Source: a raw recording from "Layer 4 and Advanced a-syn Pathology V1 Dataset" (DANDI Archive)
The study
The authors inject alpha-synuclein preformed fibrils, which seed Lewy-like aggregates, into mouse primary visual cortex (V1) and image neuronal calcium in vivo: layer 4 in Scnn1a-Cre:GCaMP8s mice 3-6 months later, and a Thy1-jRGECO1a group at an advanced stage.

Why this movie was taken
It is one of many runs collected to follow V1 activity after injection. Live Scnn1a-Cre:GCaMP8s mouse 1152, 5 months after injection, spontaneous run; the file does not say whether it got fibrils or was a control. GCaMP8s, mainly in layer 4 excitatory neurons, brightens when they fire; aggregates are not labelled. Left: two-photon fluorescence, fixed contrast. Right: same field, dF/F against each pixel's 30th percentile in this clip, black 0% to white +113%; fine speckle is noise, embossed edges are motion. Raw rate 10 Hz, 4 frames averaged, so 0.4 s per frame; 150 frames, 0-59.6 s, cut from raw frames 331-930 of 3000. Single spikes and fast onsets are not resolved, and steadily bright cells may look dark on the right. Rigidly aligned and smoothed; no bleaching correction. Scale not recorded; the view may be rotated or mirrored.

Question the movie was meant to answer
Which cells, if any, change in fluorescence during spontaneous activity, when, how often, and are changes shared between cells?

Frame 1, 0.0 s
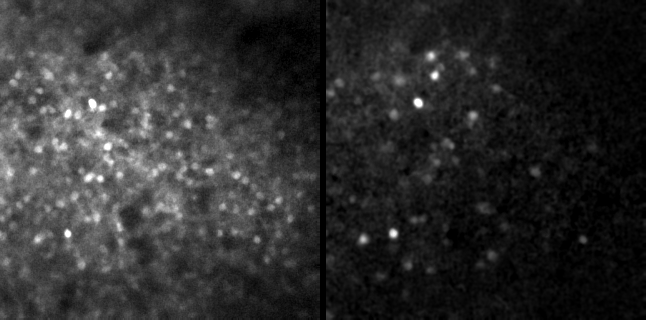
Layer 4 excitatory neurons of this mouse's visual cortex are firing sparsely as the clip opens: of the many GCaMP8s-labelled cell bodies packed across the field, four or five stand well above their own baseline and perhaps two dozen are mildly raised. Layer 4 is the main thalamic input layer of V1, where small excitatory cells amplify visual drive through recurrent synapses and pass it to layer 2/3. When a cell spikes, calcium enters through voltage-gated channels, binds the sensor and brightens it, then is pumped out over a few hundred milliseconds or more, so a glowing soma reports recent spikes, probably a burst in the strongest cells.

The active cells lie scattered among quiet neighbours, with three strong ones loosely grouped and two others active together some distance away; one frame cannot say whether they share input. Several somata are bright in raw fluorescence yet near baseline in dF/F, which fits high sensor expression or steady calcium rather than a fresh event. Dark gaps among the cells are probably blood vessels, and the dim margin may be shadowed or less labelled tissue.

The run asks how often cells fire and whether they fire together. In the wider study, seeded synuclein aggregates might alter that, but this animal's treatment is unknown.

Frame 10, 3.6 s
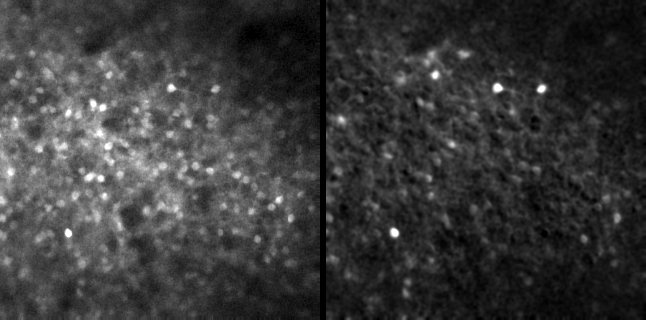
Firing passes from one small set of layer 4 neurons to another rather than sweeping the whole population. The cell that opened brightest fades over about 2.4 s and is near baseline now; that is slow for GCaMP8s clearing a single event (half-decay about 200 ms in mouse brain, PMC10060165), so its spiking probably tapered off instead of stopping abruptly. Meanwhile two neurons near the dim margin climb from little or no signal, both clearly raised by 0.8 s and now among the brightest. Their overlapping rise suggests shared input or local recurrent excitation, but one dips at 2.8-3.2 s while the other keeps climbing, so they are not locked together.

The two cells earlier described as active together have separated: one has lost half its signal by 1.6 s and keeps sinking, while its neighbour dims, then rebrightens, consistent with renewed firing. One cell in the original loose group stays raised throughout, probably by repeated spiking. The diffuse rise across the labelled tissue now coincides with embossed motion edges, so it is weak evidence for population-wide activity.

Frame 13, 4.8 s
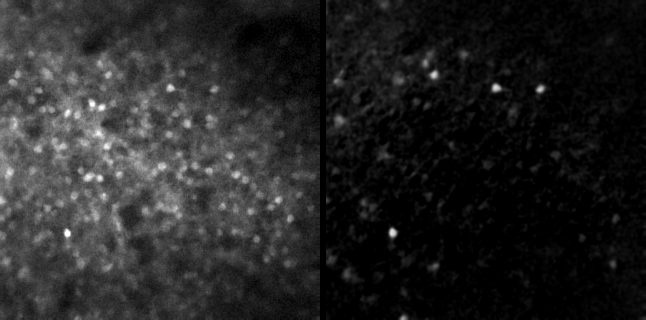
The population quiets while a few layer 4 neurons outlast it. The diffuse signal between somata, mostly dendrites, axons and out-of-focus cells, eases from 3.6 to 4.4 s, then falls sharply by 4.8 s. At 4.0 s this glow persists although the embossed edges weaken, so edge artefact alone does not explain it; shared neuropil activity is plausible. However, raw light at 4.8 s drops by 10-15% everywhere, as much in the dim margin as in the labelled tissue, so a field-wide brightness or focus change could contribute.

The two neurons near the dim margin stay strong through 4.4 s and dim together at 4.8 s, but that shared drop is confounded by the global one. A thin process, probably a dendrite, is raised beside one of them and points toward the other, though this does not show a synapse. The most persistent cell is the neuron of the separated pair that had rebrightened: it stays high throughout, consistent with continued spiking. The long-raised soma of the original loose group slips at 4.8 s, and a mildly active cell mid-field fades to near baseline. Beside that loose-group soma, a neighbour becomes distinct at 4.0 s and remains raised, probably a modest local recruitment.

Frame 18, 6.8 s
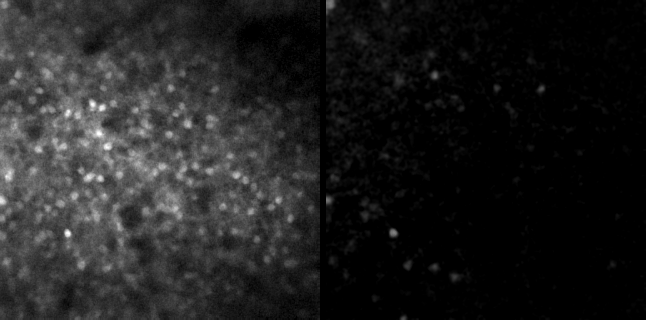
Firing keeps ebbing in this patch of layer 4, mostly as a gradual run-down of the cells already active. The two neurons near the dim margin decline over these 2 s, losing half their signal in about 1 and 1.5 s. One is almost at baseline by 6.8 s, while its partner clears slightly more slowly and stays mildly raised. Both also fade in raw fluorescence far more than the tissue around them, so a focus shift alone does not explain their decline. Such slow falls probably reflect spiking that tapers in each cell, plus calcium clearance; spikes themselves are not resolved.

The persistent cell also weakens but remains the strongest, consistent with slower continued firing. The loose-group soma and its recruited neighbour fade too, one outlasting the other.

Quieting is not complete: a soma at the field corner brightens steadily from about 5.6 s against the darkening background, so it is probably starting to fire. Near the persistent cell, one soma is weakly distinct from 5.2 s and another appears at 6.8 s beside it.

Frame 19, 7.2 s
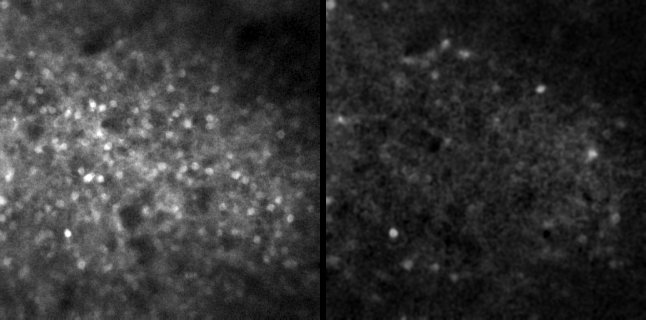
Diffuse signal returns across this patch of layer 4 within a single 0.4 s step, ending the run-down. Many dendrites, axons and out-of-focus cells becoming active together, perhaps from a shared thalamic or cortical input, could produce it. However, the dim margin gains the same fraction of raw light, about 19%, as the densely labelled tissue, and almost every bright soma gains too. The margin only looks weaker because dim pixels are damped in dF/F. So uniform a change fits a field-wide brightness change at least as well as neural firing, and how much of the rise is neural is unclear.

A handful of somata rise well beyond it. Of the two neurons near the dim margin, the slower-clearing one rebrightens while its partner stays near background, so renewed firing in one cell alone is plausible and fits their earlier independence. A new hazy spot with a halo appears on the side of the field away from the persistent cell, perhaps an active soma slightly out of focus. Two somata beside the probable vessel at the upper tissue border and one near a field edge also step up, probably local recruitment. The persistent cell stays raised.

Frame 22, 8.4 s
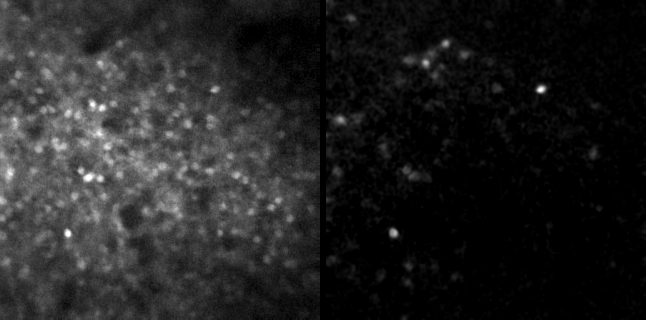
The slower-clearing neuron near the dim margin is probably firing again: it climbs through 7.6 s to near the top of the dF/F range by 8.0 s and is still very bright at 8.4 s. Because it brightens while the diffuse signal falls, this supports the renewed firing suspected earlier, independent of the surrounding population, and repeated spikes are likely.

That diffuse signal eases at 7.6 s, is embossed by motion at 8.0 s, then collapses at 8.4 s as raw fluorescence dims by 11-13% across labelled tissue and dim margin alike. A shared neuropil event ending is possible, but a field-wide brightness or focus change could do the same. The hazy soma peaks at 7.6 s and then fades stepwise, starting before the collapse, as expected for calcium clearing after a short burst.

Local activity survives elsewhere. Beside the probable vessel at the upper tissue border, a soma joins already active neighbours at 8.0 s and strengthens at 8.4 s, probably local recruitment, and a soma near the field edge stays strong through the collapse. The persistent cell peaks around 8.0 s and then weakens.

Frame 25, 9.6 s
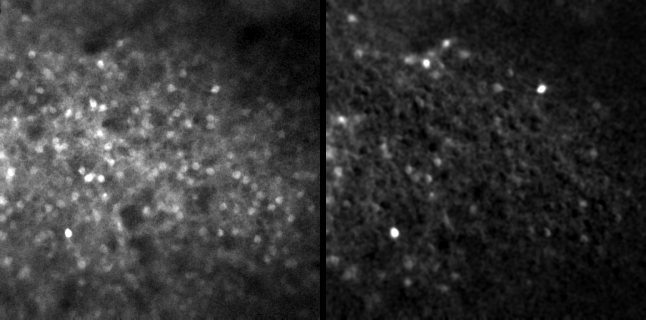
Firing strengthens in several layer 4 neurons at once, most of them already active, while most labelled cells stay close to baseline. The strong somata sit at or below their 8.4 s level at 8.8 s, as the background reaches its lowest point. The persistent cell and one soma in the cluster beside the probable vessel then brighten sharply at 9.2 s and stay high at 9.6 s. Two other members of that cluster climb more modestly over the same two steps, and three somata near one field edge strengthen with them, one of which had been silent. These gains are larger than the general brightening would give, so renewed spiking is likely, and their shared timing across separate sites makes a common input plausible. The margin neuron stays near the top of the range, consistent with sustained spiking.

The diffuse signal returns more gradually than at 7.2 s, with strong motion edges by 9.6 s; raw light rises by about a fifth everywhere, including the dim margin, so a shared neuropil rise is possible but not shown. The mid-field group remains only modestly raised, and its apparent brightening is confounded by motion.

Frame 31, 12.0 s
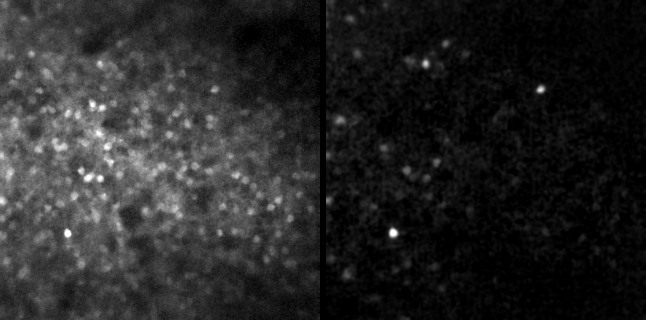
Firing winds down across the active layer 4 neurons, but not equally. The persistent cell stays near the top of the range throughout, so it is probably still spiking repeatedly. The margin neuron holds through 10.8 s and then weakens while remaining clearly raised. The strongest soma beside the vessel does the same, and its neighbours fade with it. This slow decline fits spiking that tapers off, with calcium clearance following.

The modest mid-field somata stay raised at 10.4-11.2 s as motion edges weaken, so their activity is real rather than an edge effect. They weaken by 12.0 s but remain distinct against the darkened background, while the somata near the field edge lose about half their signal, without any clear new recruitment.

Diffuse signal eases to 10.8 s, is embossed again at 11.6 s, then falls at 12.0 s with broad raw dimming. Similar drops came at 4.8 and 8.4 s. Their repetition could reflect shared neuropil activity, but dimming that also reaches the dim margin keeps a recurring brightness or focus change equally plausible, so the final synchronous fade is weak evidence of coordinated silencing.

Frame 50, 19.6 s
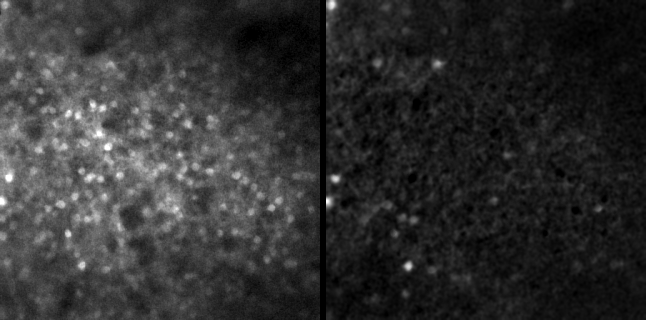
The active set of layer 4 neurons turns over: the cells that dominated until 12 s fall silent or nearly so, and a different few take over. The margin neuron is near background by about 15 s. The persistent cell declines more slowly, reaches its low around 17.6-18.4 s and lifts slightly at 18.8-19.6 s. Their long spiking bouts probably end, with calcium cleared afterwards.

Two somata at the field edge replace them. One, already modestly raised through the previous seconds, strengthens, and its neighbour emerges at 14.4 s and is strong by 16.0 s; both stay high to 19.6 s, so shared input is possible. Near the persistent cell, one soma rises by 14.4 s and fades, while its close neighbour brightens by 16.0 s and lasts. Such a handover argues for cell-specific firing. A corner soma also becomes sustained, and one inward soma is raised only around 14.4-15.2 s, probably a short burst.

At 19.6 s, a soma beside the previously strongest one in the vessel cluster brightens, probably newly recruited. Diffuse signal returns gently from 18.4 s, but dark spots at some somata keep a depth shift possible.

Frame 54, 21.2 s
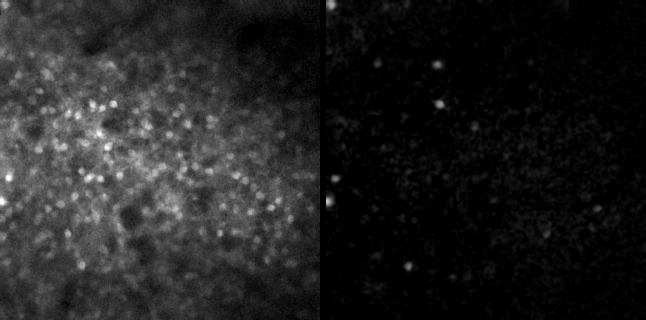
Two layer 4 neurons that had been quiet fire in turn while the older active set runs down. One, mid-field, becomes distinct within a single 0.4 s step at 20.4 s and then fades over the next 0.8 s, as expected for a short burst followed by calcium clearance. A second, just below the vessel cluster, appears at 20.8 s and brightens further by 21.2 s, also in raw fluorescence, so continued spiking is likely. It rises as the background collapses, so a general brightness shift cannot explain it, and the staggered onsets suggest separate drive.

The vessel cluster soma recruited at 19.6 s peaks at 20.0-20.4 s and then weakens, its neighbour fading with it. The long-lasting soma near the persistent cell declines too. Of the edge pair, one loses about a third of its signal and the other stays strong, so their shared activity is loosening.

Diffuse signal drops at 20.0 s, partly recovers, then falls unevenly, lingering as a faint patch near the same field edge at 20.8 s. That could be local neuropil, but depth drift remains possible.

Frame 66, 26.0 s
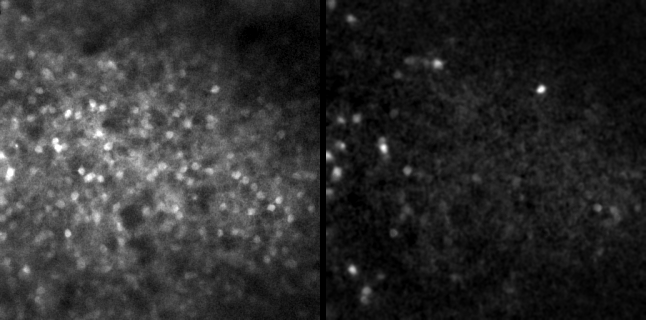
A local group of layer 4 neurons takes over in stages, the clearest clustered recruitment so far, and much of it is a return of cells that fired earlier. The cell below the vessel cluster fades from 22.0 s, and the edge pair sinks to a haze by 23.6 s. Meanwhile a soma inward from that edge, modestly active at 9-11 s, appears at 22.0 s and strengthens. The margin neuron of the first 12 s rises again at 22.8 s and stays bright, and two somata near the lower field edge emerge by 23.6 s. Their staggered onsets and long elevation fit separately driven, repeated spiking; their return suggests a recurring subset.

At 25.2 s four somata near the inward cell step up together within 0.4 s, some at positions also raised around 9-11 s. Fine processes, probably dendrites or axons, and local neuropil brighten among them while tissue farther away stays dark, so a uniform focus shift is an unlikely cause. Shared input or recurrent excitation is plausible. At 26.0 s the processes have faded but most of the somata remain raised, and the vessel cluster soma first recruited at 19.6 s rebrightens, probably with renewed firing.

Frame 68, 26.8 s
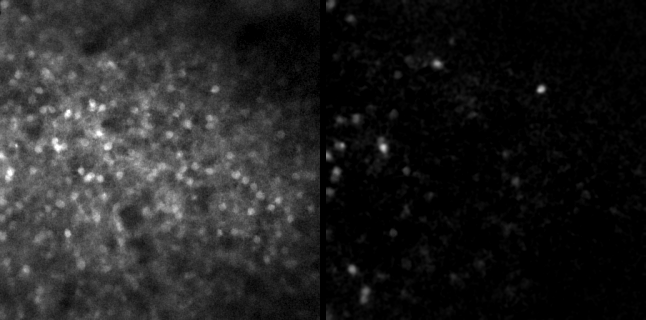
The staged group of layer 4 neurons keeps its calcium raised while the tissue around it goes dark, so these few cells are probably still spiking, some at a declining rate. The inward cell, the margin neuron and the two near the lower field edge all stay distinct, though most are weaker by 26.8 s. The vessel cluster soma that rebrightened by 26.0 s dips only about as much as the background and stays clearly distinct, so its firing is probably prolonged rather than a short burst.

Weaker activity ends sooner. Two modest somata on the far side of the field dim at 26.4 s and are nearly gone at 26.8 s. A few mid-field somata stay faintly visible, but there is no convincing new recruitment.

Diffuse signal falls in two steps, the larger at 26.8 s, with raw dimming of 6-7% that is the same in the dim margin as in the labelled tissue. Waning neuropil activity and a field-wide brightness or focus change both remain possible, and either could exaggerate the shared somatic fading.

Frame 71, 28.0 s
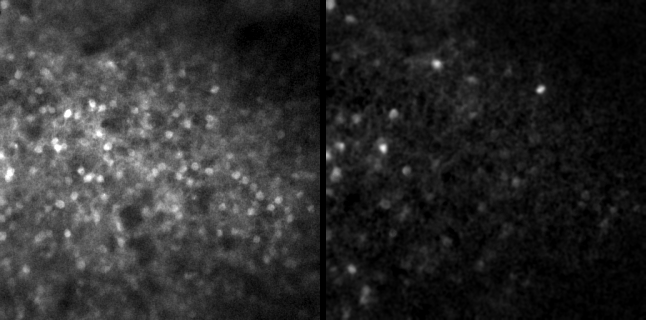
The staged group of layer 4 neurons holds its calcium at unequal levels rather than firing as one. The inward cell and the margin neuron stay strong, consistent with continued spiking. The two somata near the lower field edge are weaker than at 26.0 s; most of that loss had come by 26.8 s, and since then one is nearly level while the other slips a little as the background rises. Their spiking has probably slowed, but both remain clearly raised.

Near the inward cell, a barely raised soma brightens over three successive steps to become clearly distinct by 28.0 s. Its gain exceeds that of most neighbours, so gradual local recruitment is likely. Another soma nearby strengthens modestly.

The vessel cluster soma holds its signal to 28.0 s, which supports prolonged firing.

Diffuse signal creeps back across the tissue without a matching rise in most somata; weak neuropil activity or a general brightness change could explain it.

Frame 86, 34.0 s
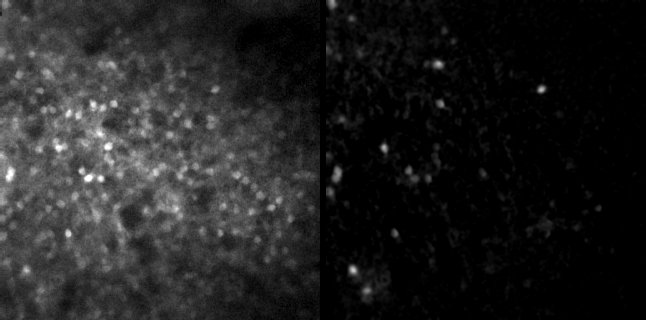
Layer 4 firing keeps turning over around a few long-lasting cells. The inward cell and the margin neuron stay near the top of the range through 32.8 s, probably by repeated spiking, and weaken clearly only by 34.0 s. The persistent cell of the first 12 s returns as well: it climbs from 29.6 s, peaks near 30.4 s and is declining by 34.0 s, a second, weaker bout.

Beside the long-lasting vessel cluster soma, the neuron that led that cluster at 9-12 s becomes strong again by 31.2 s and is nearly gone by 34.0 s while its neighbour remains raised. They neither start nor stop together, so their overlap is weak evidence of shared drive. Two field-edge neurons peak together near 30.0 s and then decline, whereas three somata below the inward cell become jointly distinct by 32.8 s and outlast the background drop, a plausible small local recruitment. The soma below the vessel cluster that burst at 20.8 s reappears at 34.0 s against dark surroundings.

The lower-edge pair strengthens by 30.0 s and stays raised, consistent with renewed spiking.

Diffuse signal collapses by 34.0 s with raw dimming of 8-11%, again leaving neuropil quieting and a brightness or focus change unresolved.

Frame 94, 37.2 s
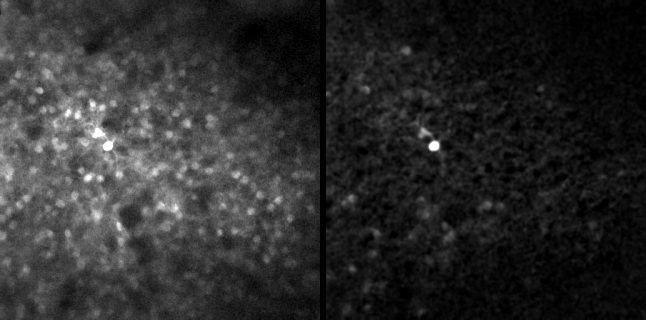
One layer 4 neuron now fires far more strongly than any other cell in view, while the previous active set runs down. Its steadily bright mid-field soma was near baseline until 35.2 s; it rises at 35.6 s, strengthens at 36.0 s and passes the top of the dF/F range by 36.8 s, so its true peak is hidden. A climb over several steps suggests accumulating calcium from a sustained, intense burst.

Fine processes, probably dendrites, emerge faintly at 36.0 s and are clear by 36.8 s; back-propagating spikes could carry the calcium rise into them. A branched bright structure beside the soma rises later, and could be its dendritic branch point or an adjoining cell recruited with it.

The cell bordering the dim margin, the inward cell, the vessel cluster and the lower-edge pair fade, mostly by 36.0 s, consistent with slowed firing and calcium clearance. Diffuse signal returns broadly at 37.2 s, but raw detail softens, so a depth shift may contribute; it cannot explain so local a rise.

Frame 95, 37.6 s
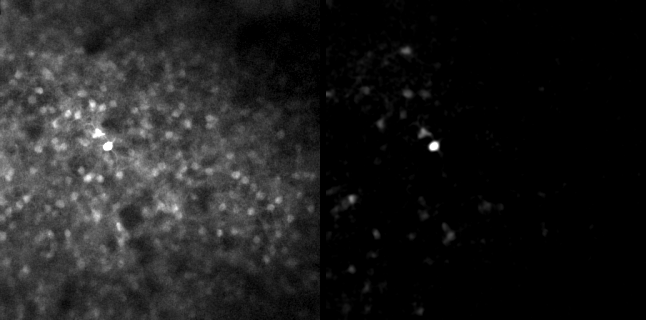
The intensely active mid-field neuron holds its calcium high while the signal around it collapses, so it is probably still spiking or has only just stopped. Its soma remains above the top of the dF/F range, which hides any early decline. Its fine processes fade almost completely within this 0.4 s step. Thin dendrites can clear calcium faster than a soma because they have more membrane per volume, but raw light also drops by about 14% across the whole field, dim margin included, so a brightness or focus change could also remove them from view. The branched structure beside it barely dims and keeps its tapered outline, still compatible with either a dendritic trunk or a second cell.

A few layer 4 somata on the vessel side become distinct as the background falls: a side-by-side pair and one nearer the active neuron. They had risen within the 37.2 s diffuse return and are left standing when it ends, so modest new firing is plausible, perhaps from shared input. A cell near the field edge has also strengthened over the last two steps. The 37.2 s diffuse return was therefore very brief, and its neural origin remains unproven.

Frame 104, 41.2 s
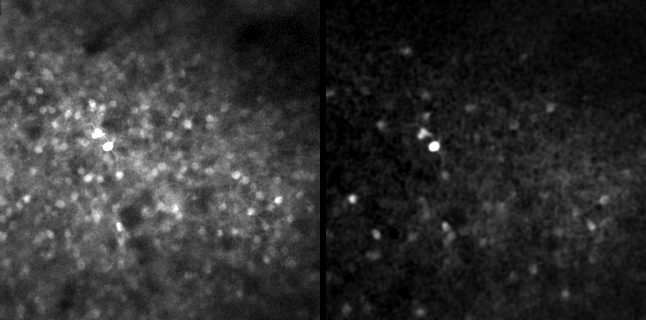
The mid-field neuron is probably still spiking repeatedly: its soma stays above the dF/F limit for a further 3.6 s, far longer than GCaMP8s needs to clear one brief burst. Slow calcium clearance in a heavily loaded cell could contribute, and saturation hides any decline. The branched structure beside it dips slightly, then strengthens from 40.0 s. That favours a second, separately active cell, though a dendritic trunk remains possible.

Other layer 4 neurons follow their own courses. A soma below the active neuron rises at 39.2 s, is joined to it by a thin process at 40.0 s, then weakens; whether they are connected is unknown. A cell at the near field edge strengthens by 39.2 s and holds, while the side-by-side vessel pair has faded, so its firing was brief. On the far side, two somata emerge by 38.4 s and stay raised as the background falls and returns, which supports real firing.

Diffuse signal jumps at 41.2 s, with dark spots again leaving neuropil activity and depth shift unresolved.

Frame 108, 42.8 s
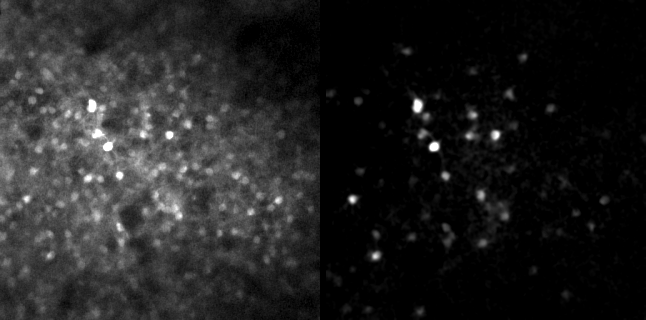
Layer 4 now produces the clearest shared activation so far: at 42.4 s about a dozen neurons, most of them across the middle of the field, brighten within one 0.4 s step. A soma above the long-active mid-field neuron passes the dF/F limit and lights up radiating processes, probably dendrites. It overlaps the spot of the cell that opened the clip brightest, so it is that cell or a touching neighbour. A mid-field trio, several cells below it and one toward the near field edge also rise, along with a local mesh of neuropil. Far-side tissue stays dark and somata there fade, so a uniform focus shift is an unlikely cause. A common input volley amplified by recurrent excitation is plausible. The soma above, two of the trio and the soma linked by the thin process were already rising at 42.0 s, so the volley may have built up from them, but order within the main step is unresolved.

By 42.8 s the processes and mesh have nearly vanished while most recruited somata stay bright, consistent with a brief volley and slower somatic clearance, though general dimming could contribute. The long-active neuron remains saturated; the soma linked to it by the thin process rebrightens, whereas the branched structure weakens.

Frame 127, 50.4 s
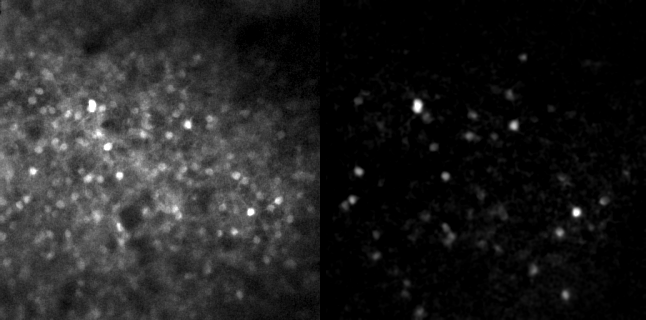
The mid-field ensemble fires together once more and then breaks up. At 44.4 s five of its cells step up within 0.4 s, processes and a faint local mesh reappear around them, and distant tissue stays dark, so a second, smaller volley from shared input is plausible. It adds a neuron just beyond the trio, which climbs to 45.6 s and stays strong.

Members then follow separate courses. The long-active neuron stays saturated to 44.4 s, drops clearly by 45.2 s, lingers at about 60-70% until 48 s and is weak by 50.4 s, probably as spiking slows and calcium clears. The soma linked to it by the thin process instead jumps at 44.4 s, holds to about 46 s and fades, so the two are not locked together. Most of the trio declines. The soma above stays near or beyond the dF/F limit for the whole interval, so the 42.4 s volley probably started or joined a sustained bout, though slow clearance could contribute.

Two neurons near the field edge brighten at 48.0-48.8 s, and on the far side one soma climbs from about 47.6 s to become very bright by 50.4 s while others emerge modestly. The 48.0 s diffuse rise comes with a small tissue shift, favouring motion over neuropil firing.

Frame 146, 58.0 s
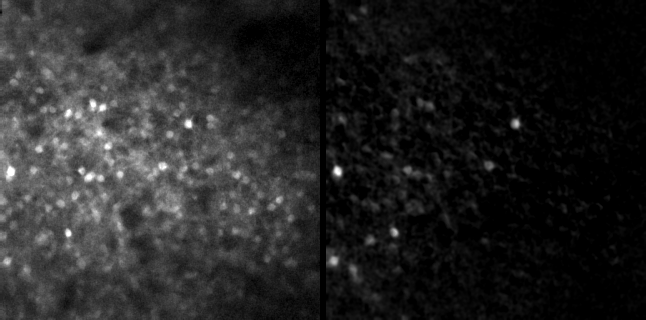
Layer 4 activity is handed over once more: most of the mid-field ensemble and the far-side neurons fall silent while cells toward the opposite field edge fire, several of them for a second or third time. The soma above the formerly long-active neuron leaves saturation and fades stepwise to near background by 58.0 s. The bright far-side soma loses most of its signal by 55.2 s. These slow declines suggest tapering spiking followed by calcium clearance.

At the opposite edge, one cell of a touching pair strengthens to 54.0-54.4 s as its partner fades, so neighbours again fire independently. A soma beyond them, also active around 25 and 34 s, emerges at 54.4 s and climbs to very bright, consistent with sustained spiking. The persistent cell of the opening returns too: it is clear by 55.6 s as a ring, probably nucleus-excluded sensor in the cytoplasm, and brightens steadily. The neuron just beyond the trio does not follow its ensemble; it peaks at 53.6-54.4 s, dips, then rebrightens at 58.0 s.

Diffuse signal builds around these edge cells by 56.8 s while the rest of the field stays dark, possibly as local neuropil activity, but strong embossing and a tissue shift at 58.0 s make its later spread unreliable.

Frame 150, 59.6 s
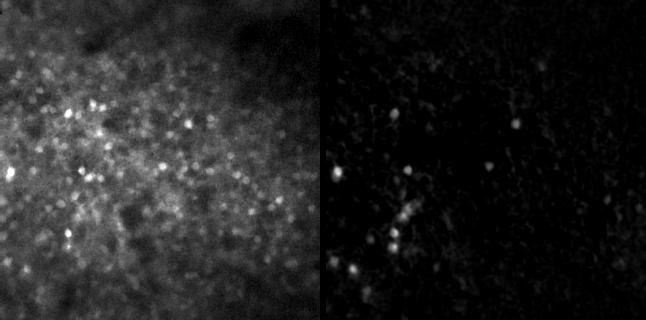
Layer 4 closes the clip with another local recruitment. Beside the persistent cell, which holds its calcium raised, a touching neighbour that had been mildly active at 54-57 s and then dipped rebrightens from 58.4 s and climbs over three more steps to match it by 59.6 s. An elongated patch just beyond them brightens on the same schedule, perhaps out-of-focus somata or local neuropil. Another soma farther away rises from 59.2 s. Most of these gains follow the background's collapse at 58.4 s and occur while other cells fade, so a uniform brightness shift cannot explain them; shared input is plausible, though focus drift could add to the patch.

The neuron just beyond the former trio holds to 58.4 s and then weakens, as does a soma near it after a brief rise at 58.0-58.4 s, consistent with slowing spikes. The very bright field-edge cell persists, probably still firing.

Over the minute, activity is sparse and rotates through bouts lasting seconds, with several cells returning for a second or third bout and occasional local sharing. Without treatment identity, none of this can be attributed to synuclein.

